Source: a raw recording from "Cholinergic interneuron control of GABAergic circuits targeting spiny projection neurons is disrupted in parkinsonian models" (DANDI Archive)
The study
The authors ask how striatal cholinergic interneurons, which release acetylcholine, act through GABAergic interneurons on spiny projection neurons, and compare healthy mice with mouse models of Parkinson's disease.

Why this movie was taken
It is one of many repeated trials imaging electrically evoked acetylcholine release in control and model mice; it was not chosen for what it shows and may be uneventful. This is a control male C57BL/6 mouse (mouse 3, slice 2, field 6, trial 1), 280 µm sagittal live slice, two-photon imaging at 920 nm. GRAB-ACh3.0 is a membrane sensor that brightens when it binds extracellular acetylcholine. Left: fluorescence, fixed contrast. Right: dF/F against the 3 s before the pulse, black -20% to white +150%. The disc is 50 µm across (0.13 µm raw pixels, enlarged 3x); corners and central dot are unscanned. The clip runs 0 to 10.43 s, 204 frames, about 0.05 s apart. One electrical pulse is logged at 4.95 s, from a bipolar electrode outside the field. Frames are smoothed over 3 frames and in space, so timing and fine detail are blurred; flicker is photon noise. Motion and bleaching are not corrected; the picture may be rotated or mirrored. No structures are labelled; drug treatment in this trial is not stated here.

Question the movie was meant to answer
Does the acetylcholine sensor signal change around the single pulse and, if so, when, where and for how long?

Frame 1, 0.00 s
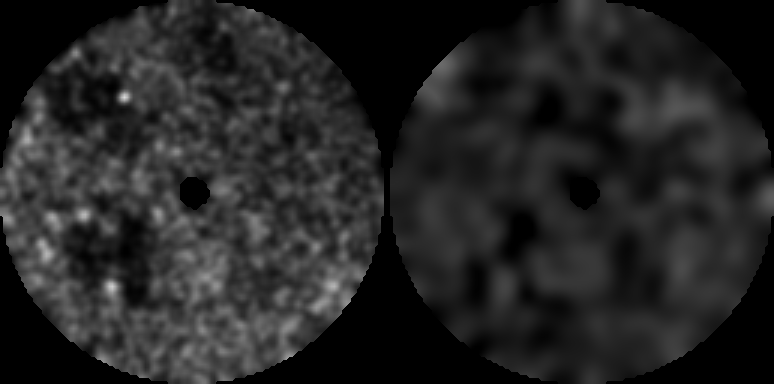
The field is a 50 µm patch of living striatal neuropil, a dense mesh of dendrites and axons carrying GRAB-ACh3.0 in their membranes. Fluorescence fills most of it as a fine grain, as expected for a membrane sensor on processes too thin and crowded to separate. The dim gaps, roughly 10 µm across, are probably cell bodies, perhaps spiny projection neurons, whose interiors hold little sensor; vessels or poorly expressing tissue could look similar. The few bright points may be dense membrane or trapped sensor protein.

Cholinergic interneurons are sparse, but their axons branch very widely, and in slices many fire spontaneously. Released acetylcholine reaches muscarinic receptors and nicotinic receptors, including those on GABAergic interneurons that inhibit projection neurons, until acetylcholinesterase breaks it down. The coming pulse should depolarize local axons together, testing how much acetylcholine they release and how long it lasts.

For now the tissue is unstimulated. Its dF/F sits mostly near zero, with shallow patches that photon noise could explain, so no local release event can be identified. Because dF/F is measured against this tissue's own later baseline, steady acetylcholine from tonic firing would be hidden within it: a near-zero value does not mean acetylcholine is absent.

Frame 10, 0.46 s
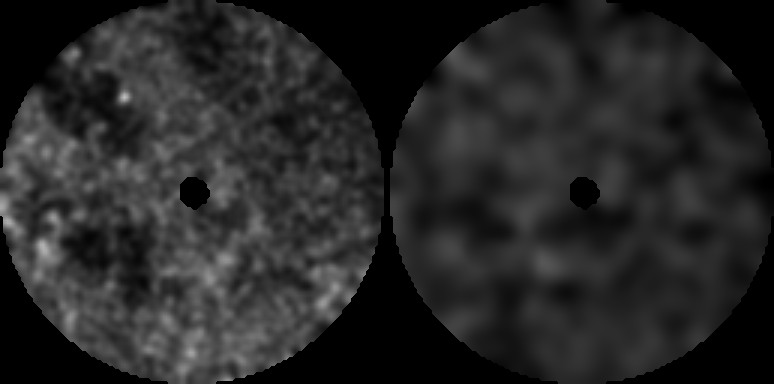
The neuropil stays at rest through this first half second, with no acetylcholine transient detectable above the noise. Faint dF/F patches rearrange from moment to moment without growing or spreading. Those that seem to last across neighbouring frames, such as a dip present at both 0.15 and 0.21 s, are partly explained by the temporal smoothing. A local release should brighten the sensor suddenly and then fade as acetylcholine is lost and the sensor lets it go; these patches instead swell and fade about equally fast, as smoothed noise does. Spontaneous firing of cholinergic interneurons may continue, but any resulting fluctuations are too small or too diffuse to resolve. The field as a whole sits about 5% above its later baseline, too even and steady to be a single release.

The sensor-poor gaps hold their positions, so they are real structures and the slice is steady. The lower gap often appears as two dim compartments, each roughly 5 µm wide, with a brighter strip between them. That could be membrane between adjacent profiles or something inside or crossing one cell body, so its identity as a single soma is less certain.

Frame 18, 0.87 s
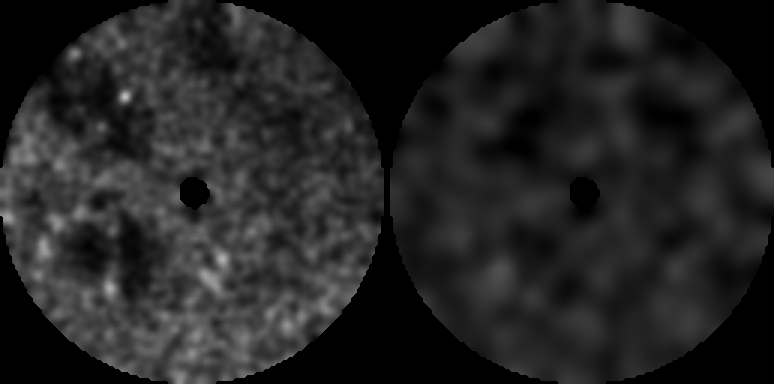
The striatal neuropil remains at rest, with no acetylcholine release resolved between 0.46 and 0.87 s. Slightly brighter and darker dF/F patches come and go within a frame or two at unrelated places. None brightens quickly and then fades over many frames, as bound sensor should after a sizeable local release. If cholinergic interneurons are firing here, their spikes are probably not synchronized enough to lift acetylcholine above the noise, and acetylcholinesterase would help keep each small release brief and local. This trial cannot separate that from silence.

The lower sensor-poor gap now shows its two compartments in most frames, with the brighter strip between them and a bright spot near the strip's lower end recurring in place. That makes the partition more likely to be real membrane than noise, perhaps two adjacent cell profiles or a process passing over one soma.

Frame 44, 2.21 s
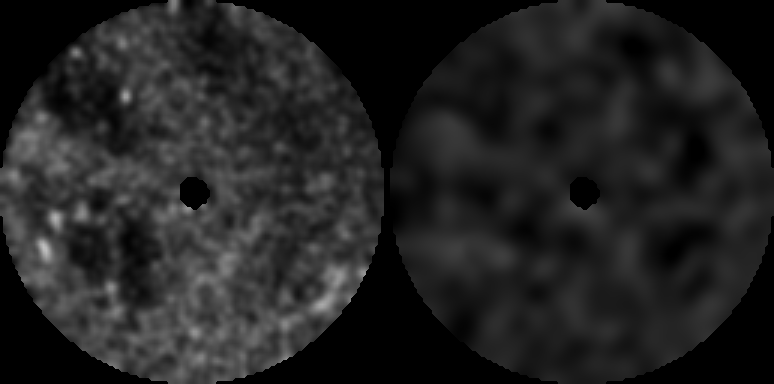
The striatal neuropil stays at rest through 2.21 s, with no acetylcholine transient resolved. The dF/F patches change place between the sampled moments, and none persists or spreads as a local release should. Averaged over the field, the signal has eased slowly, from about 5% above the later pre-pulse baseline in the first half second to about 1% above it by 1-2 s. Early bleaching or settling of the sensor under the laser is the simplest explanation; a slow fall in ambient acetylcholine would look the same, so this trial cannot tell how steady tonic release is. From 1.95 s the frames contribute to the baseline themselves, so near-zero dF/F is now partly built in.

Bright points beside the lower sensor-poor gap, and a brighter band at the field's edge, recur in fluorescence without a matching lasting rise in dF/F. They are probably concentrations of sensor, in surface membrane or trapped inside cells, rather than sites of acetylcholine release; some could be autofluorescence. The lower gap keeps its two compartments, consistent with real structure.

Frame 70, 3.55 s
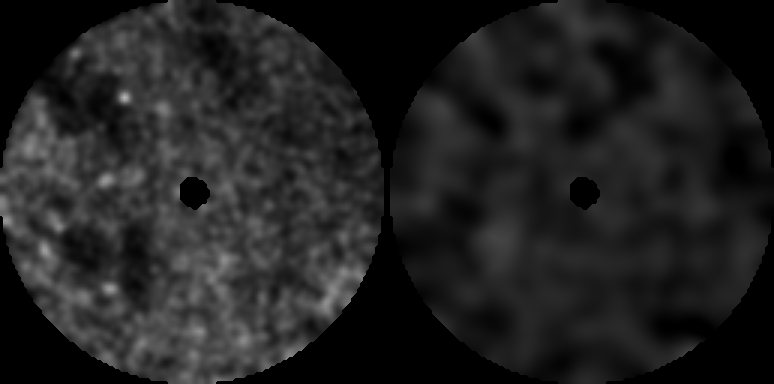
The striatal neuropil is still at rest between 2.21 and 3.55 s, with no acetylcholine transient above the noise. The strongest dF/F patches, such as a small bright one at 2.67 s that reaches about 25-30%, are gone by the next sampled moment about 0.2 s later and do not spread. That patch rises and falls equally fast, over about four frames, whereas release should give a sudden rise and a slower fade, so photon noise is the simpler explanation. Small releases from single cholinergic axon sites could still go unseen.

Fluorescence shows no obvious stepwise or progressive change over this interval, so the tissue is probably approaching the pulse in a stable state.

The sensor-poor gaps stay in place. At 2.88 s one compartment of the lower gap looks rounded, with a brighter margin, which modestly favours a cell profile bounded by sensor-bearing membrane. The bright point beside the upper gap also recurs without a sustained dF/F rise, again suggesting a local concentration of sensor rather than a release site.

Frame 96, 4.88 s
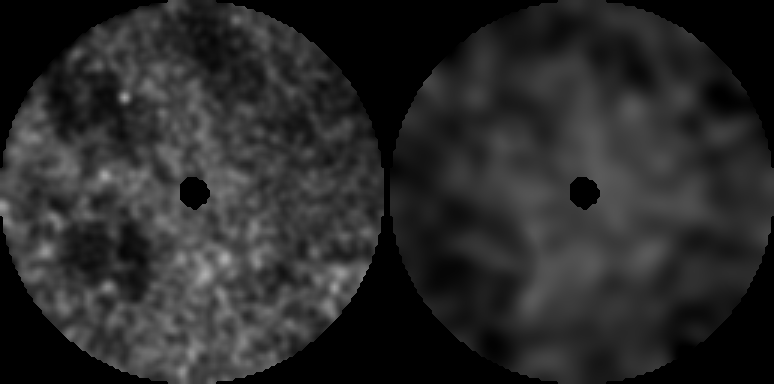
The neuropil is probably beginning to release acetylcholine, after staying at rest through 4.68 s. At 4.88 s, dF/F rises together across the central neuropil, to very roughly 20-35%, far broader than the earlier isolated patches; one at 4.21 s was gone by 4.42 s. Coherent brightening fits many cholinergic axon sites releasing together and their acetylcholine binding nearby sensor, rather than one bouton acting alone.

The rise appears before the logged 4.95 s pulse, but the three-frame smoothing can pull post-pulse signal into this frame, so it is not evidence of earlier release. A spontaneous synchronous event is possible but less likely. Nor does the brighter centre show where release began: if the disc is scanned in a spiral ending at the centre, that tissue would simply have been sampled later than the edge. The sensor-poor gaps stay dim and in place, arguing against slice movement. Persistence in the coming frames would confirm release.

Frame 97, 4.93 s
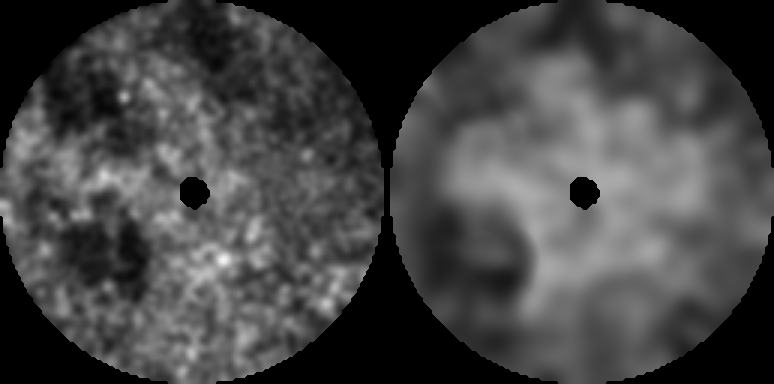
The striatal neuropil is now clearly releasing acetylcholine: the rise first seen at 4.88 s has persisted and grown within one frame, from roughly 20-35% to about 60-90% dF/F across the central tissue, with raw fluorescence brightening too. A rise this fast and broad suggests that the pulse fired many cholinergic axons almost together, flooding the space between processes before acetylcholine could be cleared. The frame's slight lead over the logged pulse still fits temporal smoothing, so it gives no exact latency.

The lower sensor-poor gap rises much less than the neuropil along its border: about 25% in one compartment and in the strip, and about 45% in the compartment nearer the centre. This fits a cell interior with little surface sensor, seen with some responding membrane above, below and around it, and argues against a flash of stimulus light. The bright points beside the gap barely change, so they may hold sensor that acetylcholine cannot reach. The outer tissue has also risen, but less; scan timing or smoothing could explain this, so it does not show acetylcholine spreading outward.

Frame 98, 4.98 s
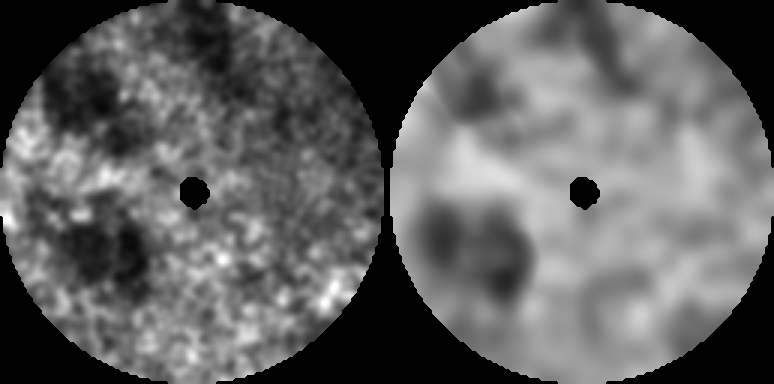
The acetylcholine response now fills nearly all the neuropil. The outer tissue has climbed from roughly 20-40% to about 60-95% dF/F in one frame, while the centre has risen only modestly further, to about 90%. Acetylcholine diffusing through crowded tissue would probably cover only several micrometres in 50 ms, even without acetylcholinesterase, so it could hardly have travelled from centre to edge; modelling of striatal release likewise finds short-range, short-lived acetylcholine (PMC8878708). Axon sites throughout the field probably released together, and the apparent central lead probably came from scan timing and smoothing.

Neuropil with dim resting fluorescence reaches a similar dF/F to brighter neuropil, suggesting that sensor expression varies more than acetylcholine exposure does. The strongest response, around 120%, lies between the upper and lower gaps. Denser release sites could explain it, but so could less unresponsive background there.

Both gaps and a narrow band at the field's edge now stand out as weak responders, as expected of sensor-poor cell bodies, a process or a vessel. Around the lower gap the weak zone is one rounded patch roughly 14 µm across that takes in both compartments, the strip between them and the bright points at its margin. The strip responds no more than the compartments, so it need not be surface membrane: one cell body with sensor or autofluorescent material inside would look like this, as could two touching cells.

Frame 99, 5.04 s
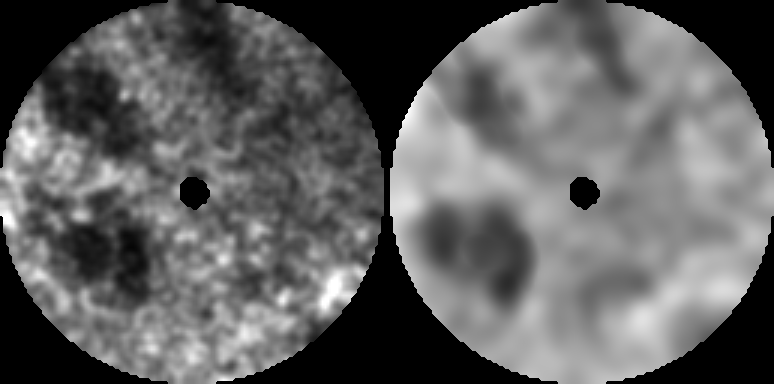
Acetylcholine release has probably passed its peak, and clearance is starting to win. Across the central neuropil, dF/F slips from roughly 90-100% to 70-80%, while the outer tissue stays near its previous level or slightly above. If the centre is sampled at a different point in each scan, as its earlier lead suggested, it could also show the fall first; this pattern need not mean acetylcholine is moving outward. A short release burst followed by diffusion and breakdown by acetylcholinesterase would produce such an early turn. The sensor must still release its bound acetylcholine, so the true extracellular pulse is probably shorter than the fluorescence. One noisy, smoothed step cannot give a decay rate.

The strong response between the two gaps has softened, whereas a patch in the outer neuropil remains near 120%. The sensor-poor gaps still respond weakly in the same places, so the central decline is unlikely to be slice movement.

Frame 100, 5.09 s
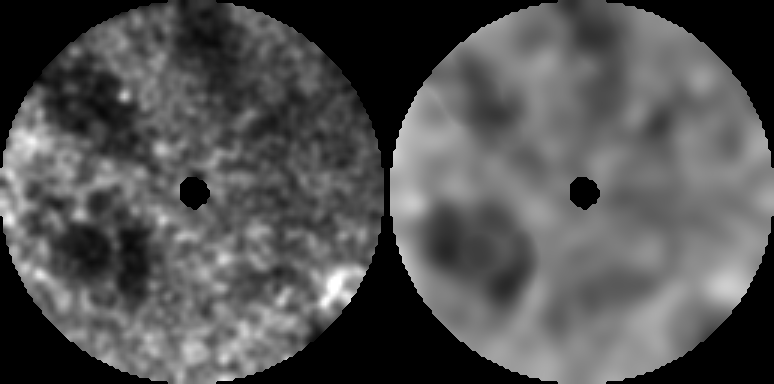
Acetylcholine clearance now outpaces release across the whole neuropil. The central tissue slips further, from roughly 70-80% to 50-65% dF/F, and the outer tissue, which had held its level a frame ago, now falls too, to about 50-75% in most places. This delayed fall mirrors the delayed rise, supporting scan timing over acetylcholine moving outward. One brief release followed by diffusion away from the release sites and breakdown by acetylcholinesterase probably explains it; modelling suggests that diffusion dominates close to a release site (PMC8878708). Muscarinic autoreceptors on cholinergic axons could limit later release, but this frame cannot show that. Bound sensor still reports well above rest.

A sensor-rich spot near the field's edge stays the strongest responder, around 110%, so it probably includes surface membrane exposed to acetylcholine rather than only trapped protein. A curved patch in the neuropil between the centre and that edge responds weakly in both frames, perhaps because a sensor-poor cell or process lies partly in focus. The lower gap remains the weakest responder.

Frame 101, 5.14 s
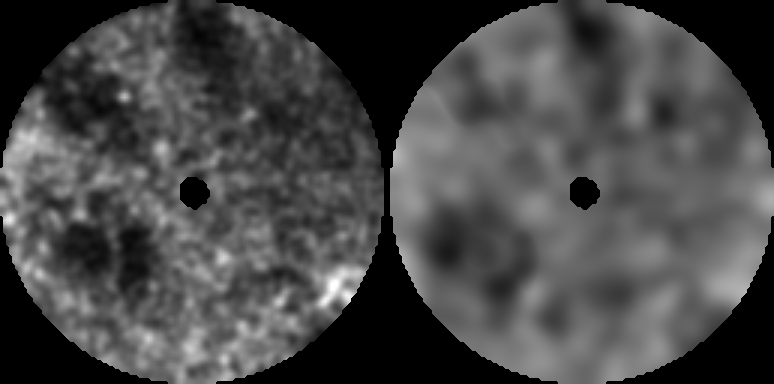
Acetylcholine clearance keeps pulling the sensor response down throughout the neuropil. Central dF/F slips from about 50-65% to roughly 40-50%, and most outer tissue to about 35-60%, so perhaps half of the central peak has gone within about 0.15 s. Centre and edge now fall together, as expected if release was brief everywhere and acetylcholine is cleared locally by diffusion and acetylcholinesterase. Bound sensor still lags free acetylcholine, so clearance may be faster than it looks.

The sensor-rich spot at the edge dims too, supporting responsive surface membrane there, but at nearly 90% it stays well above neighbours at about 50%. It may have received more acetylcholine, or hold less unresponsive background. A spot about 3 µm wide in the dimmer neuropil now sits near 10%, but it had risen to about 60% near the peak. A sensor-poor process should have been weak then too, so noise in such dim tissue is the likelier reading.

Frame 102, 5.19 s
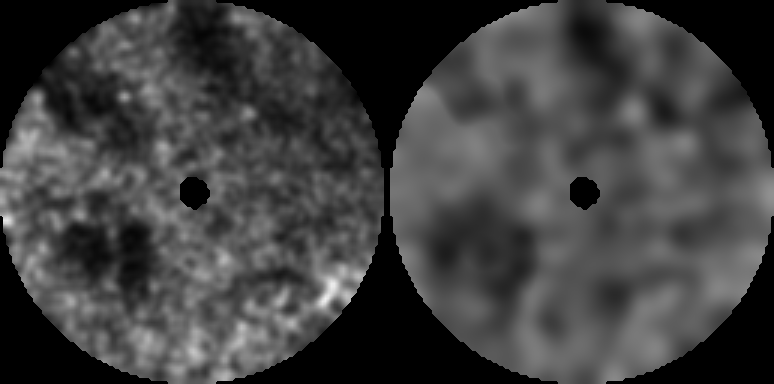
Acetylcholine is still being cleared, but the sensor response is now falling more gently. Central dF/F eases from about 40-50% to roughly 30-40%, and most outer neuropil to about 35-50%, smaller losses than in the preceding frames. A slowing fall is what a decaying response should show as less bound sensor remains to unbind. Free acetylcholine may already be near its resting level, with the remaining signal set largely by sensor unbinding, although a slow tail of release or incomplete breakdown by acetylcholinesterase could also contribute. One noisy step cannot separate these.

The neuropil remains well above its pre-pulse level almost everywhere, with no region rebounding, so there is no sign of a second release. The roughly 3 µm weak spot in the dimmer neuropil persists beside a more responsive patch, but smoothing shares noise between these frames and the spot had responded near the peak, so it is probably not a separate structure. The whole lower gap stays weak, at about 15-20%.

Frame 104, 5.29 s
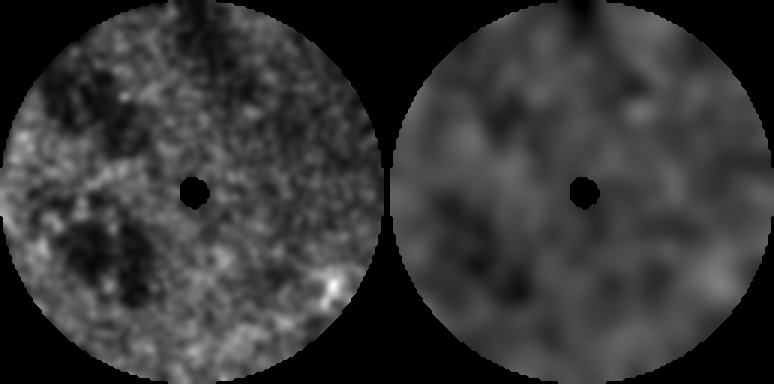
The neuropil is losing its acetylcholine signal throughout: over these 0.1 s, dF/F eases from roughly 35-50% to about 20-35% in most places. Roughly two-thirds to three-quarters of the peak has gone about 0.3 s after the pulse, without a rebound. This fits one brief, widespread release, with diffusion and acetylcholinesterase having probably removed much of the free transmitter while bound sensor catches up. Some cholinergic axons may also pause after a synchronized burst, but sensor decay cannot reveal their firing.

The sensor-rich spot near the field's edge remains above its neighbours, at about 55% against 35%, as does a small patch in the dimmer neuropil. Slower local clearance or stronger initial release could explain either, though noise could account for the small patch. The roughly 3 µm weak spot beside that patch has recovered to its neighbours' level, as noise would. The lower gap stands out less in dF/F because the surrounding response is fading; its resting structure is unchanged.

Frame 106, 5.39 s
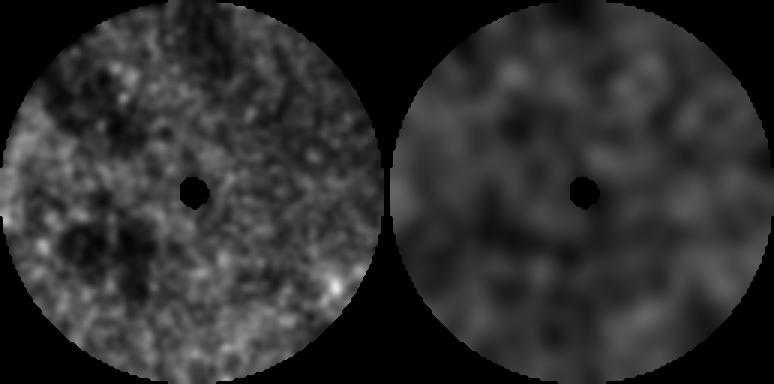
The neuropil has nearly finished clearing its acetylcholine response: dF/F slips from roughly 20-35% to about 10-25% over this 0.1 s, leaving perhaps a fifth of the peak. The signal has halved about every 0.17 s since its early fall, close to a simple exponential decay. That fits one brief release followed by diffusion, acetylcholinesterase breakdown and sensor unbinding, with no sign of prolonged or renewed release. Free acetylcholine has probably fallen sooner, so nicotinic receptors on GABAergic interneurons may have seen a shorter pulse than this trace suggests, although any inhibition they trigger is invisible here.

The sensor-rich spot near the edge is still the likeliest exception, at about 40% against 25% around it. It began higher and has also lost proportionally less, which hints at slower local clearance or sensor release, but one small spot in one trial is weak evidence. The remaining patches rearrange between frames, as noise would. Sensor-poor gaps stay in place in fluorescence but barely stand out in dF/F, as expected when the surrounding response is almost gone.

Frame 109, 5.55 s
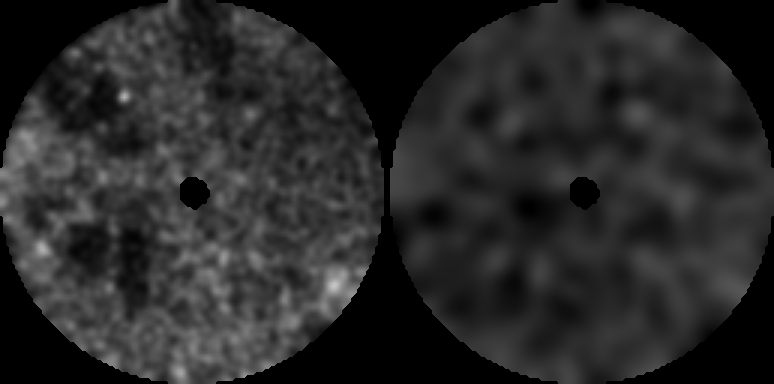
The neuropil has almost returned to its resting acetylcholine signal: dF/F eases from roughly 10-25% to about 0-15% by 5.55 s, only about 0.6 s after the pulse. The loss is now slow and close to the flicker, as expected when little sensor remains bound. Acetylcholinesterase has probably already brought free acetylcholine near its ambient level, although a small residual tail cannot be excluded.

A dark patch a few micrometres wide between the centre and the lower gap falls below baseline at 5.50 and 5.55 s. Cholinergic interneurons can pause after synchronous activation, which could lower ambient acetylcholine, but that should probably depress the sensor across the neuropil rather than in one spot. Smoothing shares noise between these frames, so this dip is not evidence of a pause; a sustained, field-wide undershoot would be. The sensor-poor gaps keep their places in fluorescence, so the fading reflects the sensor response rather than obvious slice movement.

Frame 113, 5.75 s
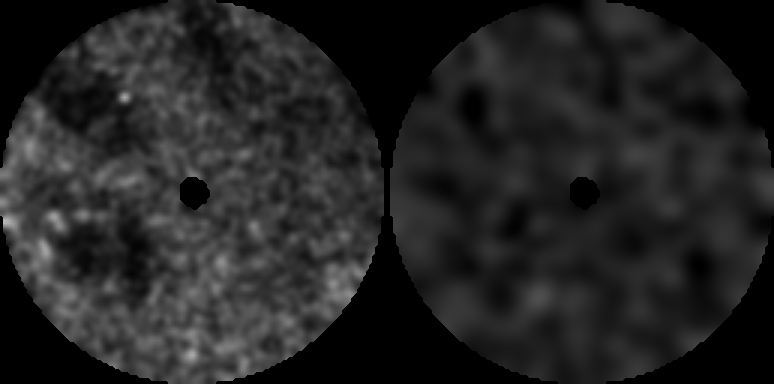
The neuropil is now back at, or very near, its resting acetylcholine signal. Over this 0.2 s, dF/F eases from roughly 0-15% to about 0-10%, averaging only about 2% over the field at 5.75 s, and the remaining patches look like the pre-pulse flicker. The detectable response has therefore lasted roughly 0.6-0.8 s after the single pulse. Clearance and sensor unbinding have probably nearly run their course, although a residual of a few percent would be hard to tell from drift.

The dark patch between the centre and the lower gap fades by 5.65 s while others appear elsewhere, so it was probably noise. No field-wide undershoot follows that would suggest a drop in ambient acetylcholine, but a modest pause in cholinergic firing could still be hidden. A dip within the upper gap recurs from 5.60 to 5.75 s; so little sensor there makes dF/F unreliable, and noise could explain it, since the slice has not measurably moved.

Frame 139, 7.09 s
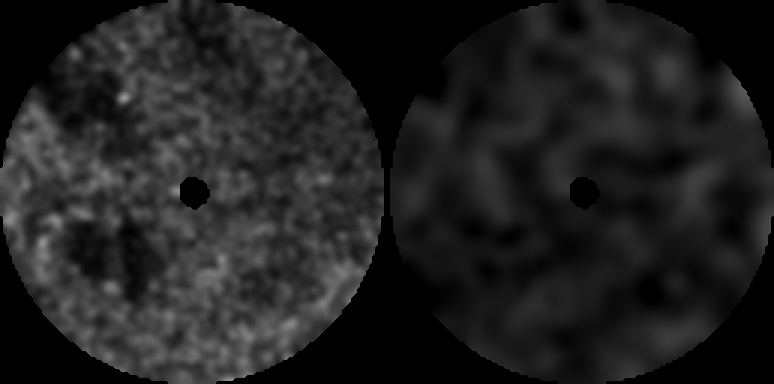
The neuropil stays at rest from 5.75 to 7.09 s: dF/F remains near zero, with no second acetylcholine release, rebound or lasting undershoot. Averaged over the field, the signal goes from about 1% above the pre-pulse baseline until 6.1 s to about 1.5% below it. The first part may be the last of the evoked response; the second fits the slow decline already present before the pulse. A dark band beside the centre at 6.42 s is gone by 6.63 s, and a bright spot in the dimmer neuropil at 6.63 s is gone by 6.88 s; both look like noise.

In other slices, cholinergic interneurons pause for about 0.6 s or longer after thalamic input makes them fire even a single spike (PMC12187130). The sensor fell quickly enough here that a large, field-wide dip or rebound should probably have shown. Its absence means either that firing changed little, or that tonic release contributes too little sensor signal for a pause to register, which is plausible because this sensor needs about 2 µM acetylcholine for a half-maximal response (PMC13174615). Local GABAergic interneurons may still be active, but this sensor cannot report them.

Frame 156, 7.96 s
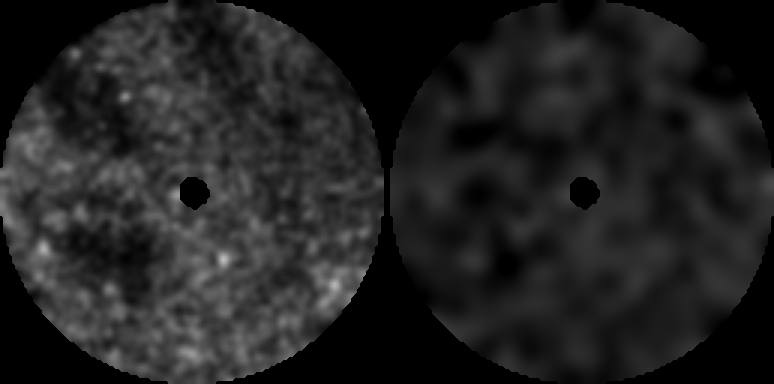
The striatal neuropil remains at its resting acetylcholine signal between 7.09 and 7.96 s, with dF/F near zero and no second release or lasting undershoot. A dark patch beside the centre at 7.40 s is gone by 7.66 s, and a bright patch in the dimmer neuropil at 7.50 s is gone at the next sampled moment, so both look like noise.

Three seconds after the pulse, the tissue averages only 1-2% below its pre-pulse level. The signal was already easing before the pulse, so slight bleaching is enough to explain this, and one pulse left no detectable change in the balance between ambient release and clearance. That does not show that the cholinergic axons are ready to release as much again. In other slices a single cholinergic interneuron driven every 5 s released acetylcholine reliably each time (PMC10611775), but only a second pulse could test recovery here.

The lower gap's dividing strip is visible through 7.81 s and blurs at 7.96 s, a flicker in photon count rather than a change in the cell.

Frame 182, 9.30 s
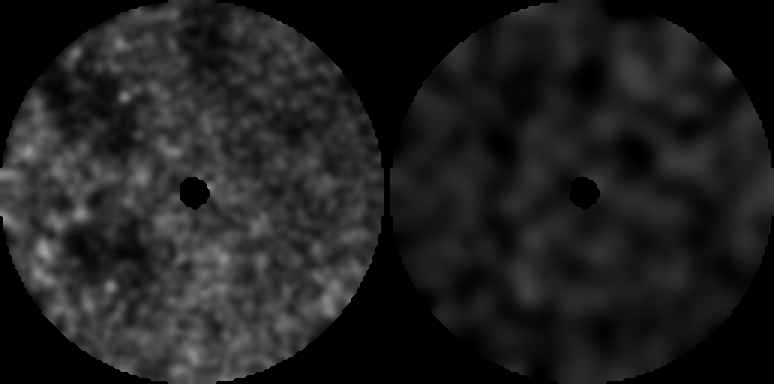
The striatal neuropil remains at its resting acetylcholine signal from 7.96 to 9.30 s, with dF/F near zero and no second release, rebound or undershoot. The largest swings fall in the dimmer neuropil: a bright patch near its edge at 8.17 s and a dark one at 8.43 s are each gone by the next sampled moment. Where sensor is sparse, the few photons make dF/F noisier, so these swings do not suggest more active cholinergic axons there.

The field-wide rise near 4.95 s is still the only one seen in over nine seconds. This makes a chance synchronous burst less likely and strengthens the case that the pulse caused it, though one trial cannot exclude coincidence. Any tonic firing between such events stays below detection.

In the lower gap, one compartment looks rounded with a brighter margin at 8.43 and 8.84 s, as at 2.88 s, again modestly favouring a cell profile bounded by sensor-bearing membrane.

